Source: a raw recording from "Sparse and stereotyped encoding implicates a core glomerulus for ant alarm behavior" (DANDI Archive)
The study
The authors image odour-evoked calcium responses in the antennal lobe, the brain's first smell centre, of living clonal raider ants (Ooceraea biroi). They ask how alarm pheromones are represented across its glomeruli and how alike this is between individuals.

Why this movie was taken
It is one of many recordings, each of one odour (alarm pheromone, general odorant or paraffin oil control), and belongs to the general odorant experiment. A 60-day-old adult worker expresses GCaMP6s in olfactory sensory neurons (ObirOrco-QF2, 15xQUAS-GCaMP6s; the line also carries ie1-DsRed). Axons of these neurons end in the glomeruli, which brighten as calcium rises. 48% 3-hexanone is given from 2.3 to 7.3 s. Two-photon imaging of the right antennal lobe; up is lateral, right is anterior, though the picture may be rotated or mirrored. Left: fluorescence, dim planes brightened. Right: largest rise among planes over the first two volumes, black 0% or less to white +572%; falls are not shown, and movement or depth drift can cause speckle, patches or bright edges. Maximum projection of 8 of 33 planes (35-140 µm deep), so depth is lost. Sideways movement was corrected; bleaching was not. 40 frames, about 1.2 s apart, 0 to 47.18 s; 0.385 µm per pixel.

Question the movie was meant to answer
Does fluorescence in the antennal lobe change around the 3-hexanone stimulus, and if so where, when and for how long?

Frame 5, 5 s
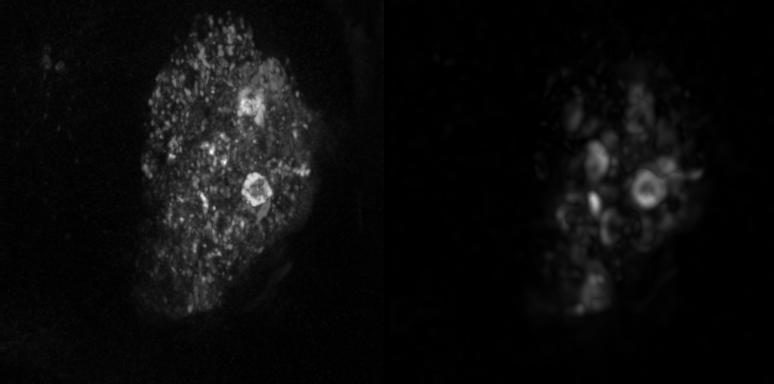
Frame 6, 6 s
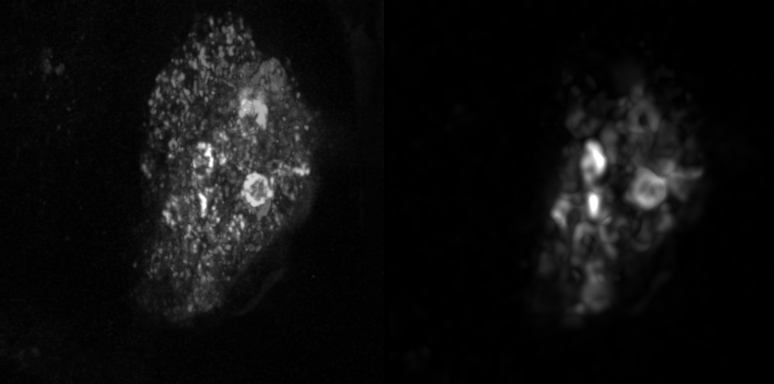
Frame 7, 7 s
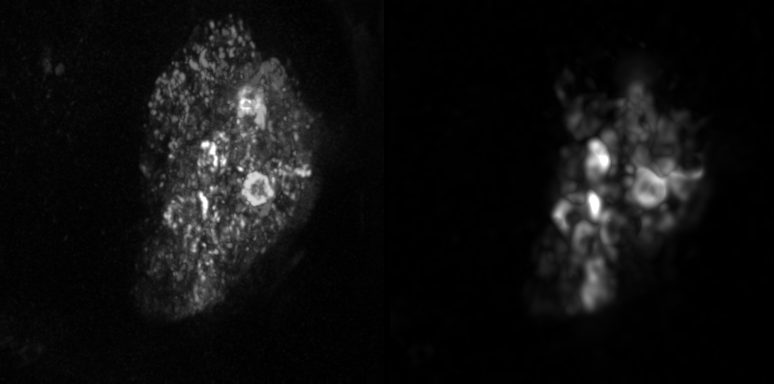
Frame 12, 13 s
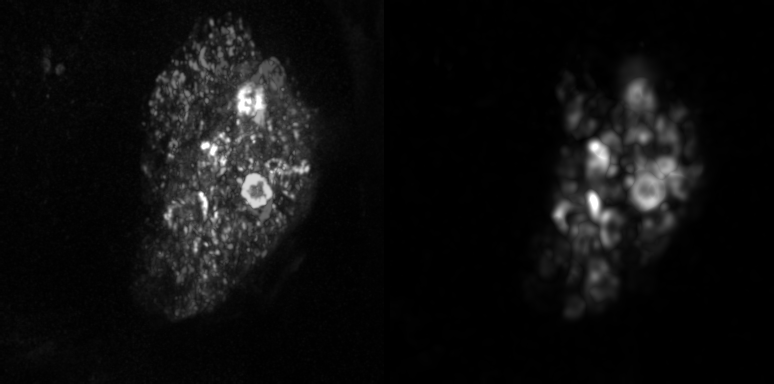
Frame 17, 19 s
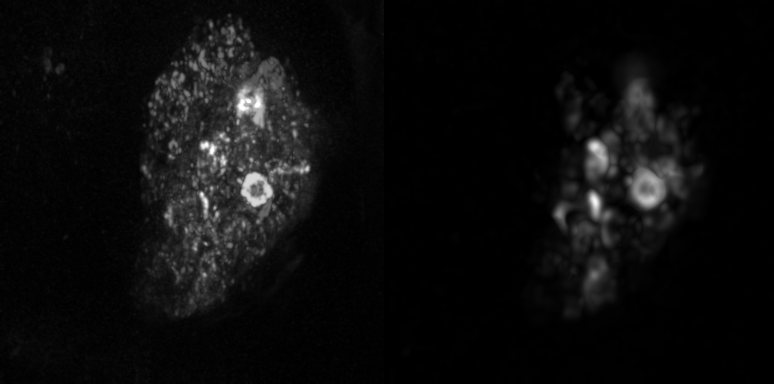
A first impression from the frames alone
The glomerulus that responds first is also the slowest to recover, keeping a strong calcium signal 40 s after a 5 s odour pulse. Seen: the first responder leads by 4 s, is overtaken by both mid-lobe targets at 6 s, and outlasts them. It is still at about +235% at 47 s, when they are below a fifth of their peak. Known: GCaMP6s unbinds calcium within seconds at most, so indicator kinetics alone do not explain neighbours in one lobe differing this much. Inference: its receptor neurons may be sensitive enough to detect residual odour, may keep firing after odour removal, or may clear calcium slowly from their terminals. Early onset with late offset is what a high-affinity receptor would give as concentration rises and then falls. Limits: the top of the indicator range may hide early decline, and planes are scanned at slightly different moments, so the lead is uncertain by up to one volume.

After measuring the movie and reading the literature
Two ant glomeruli stay lit after odour ends
In one ant, two glomeruli of the smell centre stayed bright long after a 5-second puff of 3-hexanone in both trials examined, while the neighbours measured faded sooner, but responding early did not reliably go with recovering late.

Sensory neurons of one receptor type converge on one glomerulus, so its calcium shows how long that input stays active. The first reader saw a ring-shaped glomerulus respond first to 3-hexanone and recover last.

What counts against this comes first. The pairing of early onset with late recovery is clean in 1 of 4 3-hexanone movies. In the same ant's repeat another glomerulus leads, and across 9-18 blobs per movie onset did not reliably predict persistence. In the main movie the lead is under one volume (3.1 s against 3.3-4.1 s to 20% of peak), and the ring's image changes shape at that moment, so depth change may contribute. Per-plane traces, doses, odour clearance and antennal recordings were not available.

The persistence itself holds for the ring in the main movie. It rises to about +315% and is still +237% at 47 s, while two stronger mid-lobe targets fall to 15% and 19% of peak. The projection covers 8 planes 15 µm apart, so drift could mimic a tail. In late frames whose texture matches the baseline, the ring keeps 0.83 of its peak and five others keep 0.14-0.34.

A second, more lateral glomerulus is also slow, but matched frames cut its retained signal from 0.92 to 0.53. In the repeat the two keep 0.54 and 0.57 against 0.24-0.37, with poorer depth matching; the ring sharpens only late and a blob beside it keeps 0.18. So both are slow in 2 of 2 trials, in 1 ant. In two other ants a glomerulus at a similar position is the slowest of four measured at matched depth, but identity is unknown, one movie drifts badly, and the unmatched measure in the other shows no outlier.

In the same ant's ethanol trial both glomeruli start bright (2.2 and 1.9 times quiet patches against 1.2 and 1.5 in main) and fade, at comparable depth. Carry-over from an earlier odour or spontaneous activity could explain this; trial order is not recorded.

Seen: slow calcium in two glomeruli of one ant. Untested: its cause. Continued firing, retained odour, slow receptor termination, slow calcium clearance and a partly saturated sensor all remain. A high-affinity receptor is neither supported nor excluded.

The source paper could not be opened; a related paper's caption indicates general-odorant traces in six glomeruli. The nearest paper I opened reports minute-long, receptor-specific after-responses in Drosophila. What is left is a new ant case of a known kind.

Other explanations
Rivals 1 and 3 are possible mechanisms of the best explanation, so percentages overlap.
1. High-affinity receptor sensing residual odour, so early on and late off (first reader's favourite): about 12%. FOR: earliest onset and longest tail in main; 48% odour. AGAINST: onset and tail not significantly related across 9-18 blobs in each of 4 movies (time to 20% against tail rho -0.49 p 0.08, -0.01, -0.37, -0.22); time to half against tail reached p 0.04 (rho -0.49) only in other2, which has the motion jump. The leader changes in the repeat (56% against 31%). Low power; not excluded.
2. Spontaneous or state-dependent slow activity coinciding with the odour: about 15%. FOR: both bright before ethanol. AGAINST: both rise with the stimulus in 2 of 2 same-ant 3-hexanone trials.
3. Indicator near its ceiling hiding decline: about 10% as the main cause. FOR: flat top at 10-16 s. AGAINST: slow decline to 237% by 47 s without later collapse.
4. Depth drift, projection or display: below 5% for the main ring tail, about 40% for the ring's second rise in the repeat, and a real contributor to the second glomerulus and to the frame-4 lead.

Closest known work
Nearest: PMC4735300 (opened in passages): Drosophila Or42b neurons fire for minutes after a 0.5 s pulse of some odorants, while other strong activators end in 2-6 s. Same: receptor-specific long tail after a brief pulse. Differs: fly, spikes, other odorants. What is left as new is only an instance in ant glomeruli.
PMC5960692 (opened in passages): prolonged post-odour calcium in Drosophila sensory axons. Differs: fly, no onset-offset link in passages read.
PMC6581506 (opened in passages): sensory-terminal calcium in Drosophila adapts little during sustained odour. Differs: odour stays on.
PMC11265976 (opened in passages): same ant, sensor and odour; no tail discussed in passages read.
PMC13733831 (abstract passages): spontaneous calcium in pupal O. biroi sensory neurons; a lead for rival 2.

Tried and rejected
Display clipping as the cause: rejected, the ring is unclipped. Depth drift as the cause of the main ring tail: rejected by depth-matched frames. Second glomerulus as slower than the ring: withdrawn, 0.53 at matched depth. Reading the ring's second rise in the repeat as activity: withdrawn, it comes into focus then. Early-means-late rule: not supported in 4 movies, low power. Ethanol as a clean negative control: rejected, both glomeruli start bright. A check right-panel values: discarded, overflow; left-panel values stand.

